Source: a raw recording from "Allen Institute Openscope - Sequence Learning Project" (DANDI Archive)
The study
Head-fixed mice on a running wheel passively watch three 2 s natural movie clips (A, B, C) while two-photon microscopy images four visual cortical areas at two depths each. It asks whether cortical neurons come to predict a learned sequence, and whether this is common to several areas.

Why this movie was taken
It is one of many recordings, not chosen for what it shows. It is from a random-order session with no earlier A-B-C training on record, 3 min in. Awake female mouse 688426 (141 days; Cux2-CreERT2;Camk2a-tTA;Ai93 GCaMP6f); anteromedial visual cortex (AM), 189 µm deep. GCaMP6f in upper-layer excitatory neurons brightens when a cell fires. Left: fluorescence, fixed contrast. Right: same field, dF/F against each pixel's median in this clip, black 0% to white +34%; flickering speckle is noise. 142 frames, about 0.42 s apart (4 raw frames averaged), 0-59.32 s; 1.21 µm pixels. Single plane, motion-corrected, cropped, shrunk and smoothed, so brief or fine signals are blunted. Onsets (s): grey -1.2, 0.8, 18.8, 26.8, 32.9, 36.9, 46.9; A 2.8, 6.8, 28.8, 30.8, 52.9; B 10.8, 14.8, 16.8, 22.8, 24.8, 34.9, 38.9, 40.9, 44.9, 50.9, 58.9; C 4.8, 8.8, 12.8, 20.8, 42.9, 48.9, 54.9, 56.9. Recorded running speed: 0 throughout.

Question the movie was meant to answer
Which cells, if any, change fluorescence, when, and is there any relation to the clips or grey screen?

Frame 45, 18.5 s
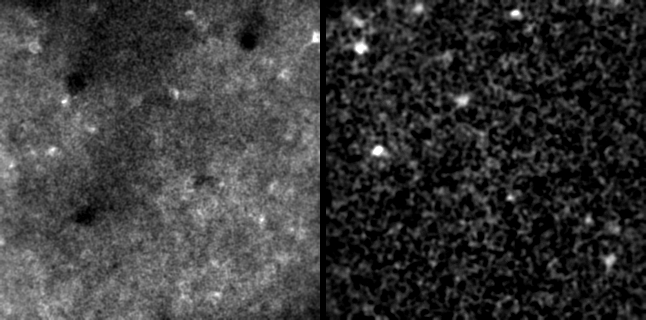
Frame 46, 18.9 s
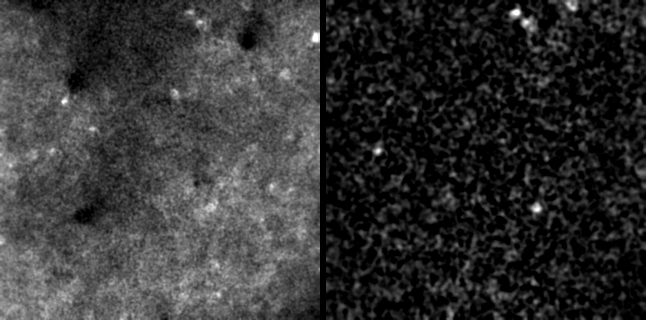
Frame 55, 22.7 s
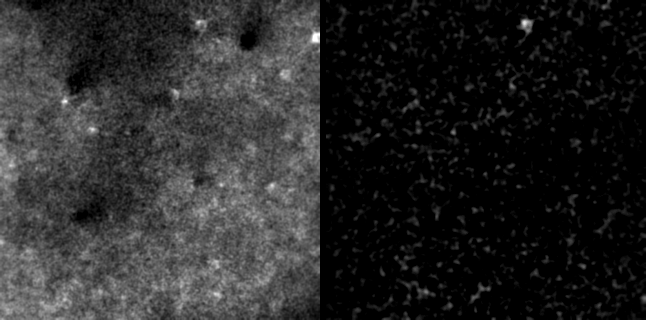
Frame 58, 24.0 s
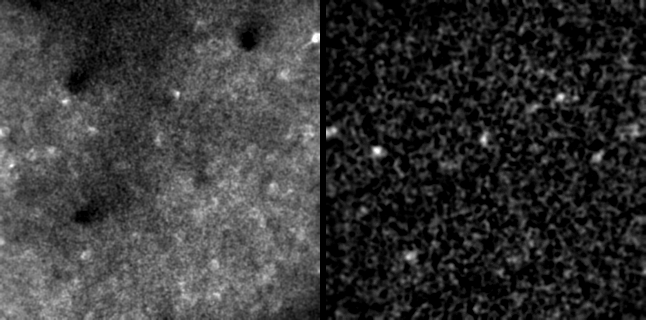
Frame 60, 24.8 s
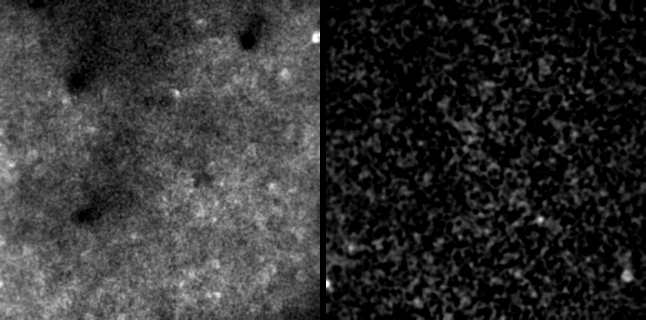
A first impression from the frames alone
The same neuron may load different dendritic branches in different bursts. Seen: at 15.1 s two processes light up, one running obliquely toward the nearby vessel and one leading deeper into the field. At 45.4 s the soma is about as bright (both above 80% in the notes), but only the deeper-going process is obvious. At 35.3 s one or two short deeper-going strands show, and at 25.2 s almost none. Established: dendritic calcium can vary by branch because back-propagation and local dendritic spikes depend on local input and inhibition. Inference: the oblique branch may have been recruited only at 15.1 s, so branch loading may not simply scale with somatic firing. The notes explain the processes only as loading by back-propagating spikes. A small axial or tilt change, or 0.42 s averaging that catches bursts at different phases, could look the same.

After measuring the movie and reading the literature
One dendrite branch dims relative to its neighbour
In 1 of 7 large bursts of one visual-cortex neuron, the outer part of one thin branch looked darker than expected from its neighbour, but noise, background subtraction, focus drift or burst timing could explain this as well as true branch-by-branch control.

When a layer 2/3 cell fires a burst, spikes travel back into its dendrites and calcium rises there. Does this AM neuron load different branches in different bursts? The decisive tests, raw 10 Hz frames over the whole session and a calibrated z-stack, could not be run, and one check came out against the claim: without flank subtraction the 'missing' branch reads 122 units (quiet SD 52) and a constant ratio is no longer rejected (p=0.089 and 0.5).

Seen: two processes leave the soma at 15.1 s, and both reappear on what looks like the same cell five days later. With flanks subtracted, the distal oblique branch falls from 363 at 15.1 s to -23 at 45.4 s (noise about 53), while the deeper-going branch is 414 and then 463. Somata are clipped, but unsaturated ring pixels show the later burst is at least as large.

The stronger wording fails. The proximal oblique part lights in 6 of 7 large bursts, in constant proportion to the deeper-going branch (p=0.78), and the distal part is weakly positive in several. The claim narrows to one distal stretch in 1 of 7 bursts, contrasted with one unusually bright burst. Constant distal ratio: p=0.0003, but 0.025 without the frame that defined the ROI. Across other ROI choices that becomes 0.023-0.24, and 0.06-0.78 against the branch's own stub. After correction for the worst of seven bursts, 45.4 s remains low against the deeper-going branch (P<=0.003), but not reliably against its own stub (<0.001 to 0.22).

Untested: cause. A small axial shift would remove the far end of a sloping branch; such shifts occur in awake mice. Static structure shows no focus change, uncalibrated. Frame averaging mixes phases: at 15.6 s the soma is high while both branches are dark. Timing alone does not explain a strong deeper-going branch at 45.4 s. A nine-burst cell in another mouse fitted fixed ratios, but the test caught only 24 of 84 simulated losses, so it is weak support.

The biology is established in kind. The nearest opened paper, PMC6821494, finds mostly global events and leaves room for local amplitude modulation. Sister L2/3 branches can differ in spike-evoked calcium (PMC8979587); awake V1 L5 branches are highly correlated (PMC6974354). Nothing new is established.

Judgement (inference): a probable ratio difference between two bursts, cause undetermined, most likely noise, focus and timing; about 15% for true branch-specific calcium.

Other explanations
Shares are rough judgements and sum to about 100%.
1) Noise, ROI choice and flank subtraction, with frames picked by eye: about 35%. FOR: distal signals are only 1.7-2.5 SD in most bursts; result lost without flanks; injection recovered 207 and 234 but only 122 in a third frame. AGAINST: worst-of-7 P<=0.003 against the deeper-going branch.
2) Axial or tilt shift moving a sloping distal branch out of plane: about 25%. FOR: only the far portion is lost; axial shifts of several microns occur in awake mice and affect thin structures. AGAINST: running 0; x-y shifts <=0.25 px; static correlation ordinary at frame 109 (70th percentile whole field, 15th local); static edge process -1.1 SD; plane-difference score -1.5 at frame 109 but also low at frames 142 and 123, where the branch is partly visible, and -0.5 at frame 37. None was calibrated in microns.
3) Burst size or phase, with different decay or distal loading in a thin branch: about 20%. FOR: frames 37/38 and 108-110. AGAINST: the deeper-going branch and soma ring are strongest at frame 109. Needs raw 10 Hz frames.
4) True event-specific branch calcium (local inhibition, bAP attenuation, or local boost): about 15%. FOR: ratio change, established biology. AGAINST: essentially 1-2 of 7 bursts, no repeat, no input or inhibition measured.
5) Another neuron's process overlapping at 15.1 s: <5%; the process is continuous with the soma and partly seen again.

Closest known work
Nearest: PMC6821494 (passages opened): in vivo motor-cortex L2/3 and L5 dendrites imaged with the soma. Same: most dendritic transients are global, and the authors state that rare independent activity does not preclude local amplitude modulation during global events; they also show branch-specific persistence. Differs: task, 15 Hz, motion-corrected contiguous dendrite, motor cortex. Left as new: nothing established; at most an unproved example in AM in passive viewing.

PMC8979587 (passages opened): L2/3 pyramidal cells whose bAPs evoke calcium in some branches but fail in sister branches. Same cell class and contrast. Differs: experimental recordings; a property of the branch rather than burst-to-burst change in an awake mouse.

PMC6974354 (passages opened): awake V1 L5, sibling branches r=0.92, rare branch-specific activity limited to the smallest events. Differs: apical tuft; ours is a large burst.

PMC7318612 (passages opened): axial shifts of several microns change fluorescence of small structures in awake mice; supports the focus rival.

PMC4243555 (abstract only): branch-specific inhibition by single interneurons, olfactory cortex.

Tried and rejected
Duplicate frames: none. Lateral motion: <=0.25 px, loss survives position tolerance. Soma saturation: present, bypassed with unsaturated ring pixels. Wide +/-3 px search: raises the floor, 373 v 122. Flank choice: five choices agree in direction, no flanks does not reject. Plane-difference z score from the 173 um recording: uncalibrated, all bursts low, uninformative. Injected branch: 207, 234 and 122 of 230. Control cell: low power, 24 of 84 blankings detected; its 'lowright' ROI was misdrawn (negative) and dropped. Processing: 4-frame averaging mixes burst phases, single-plane imaging cannot separate focus from calcium, and smoothing and display clipping blur thin processes and hide soma amplitude; these could produce or inflate the effect. Not run for lack of data: raw-frame regression, all-session bursts, calibrated z.

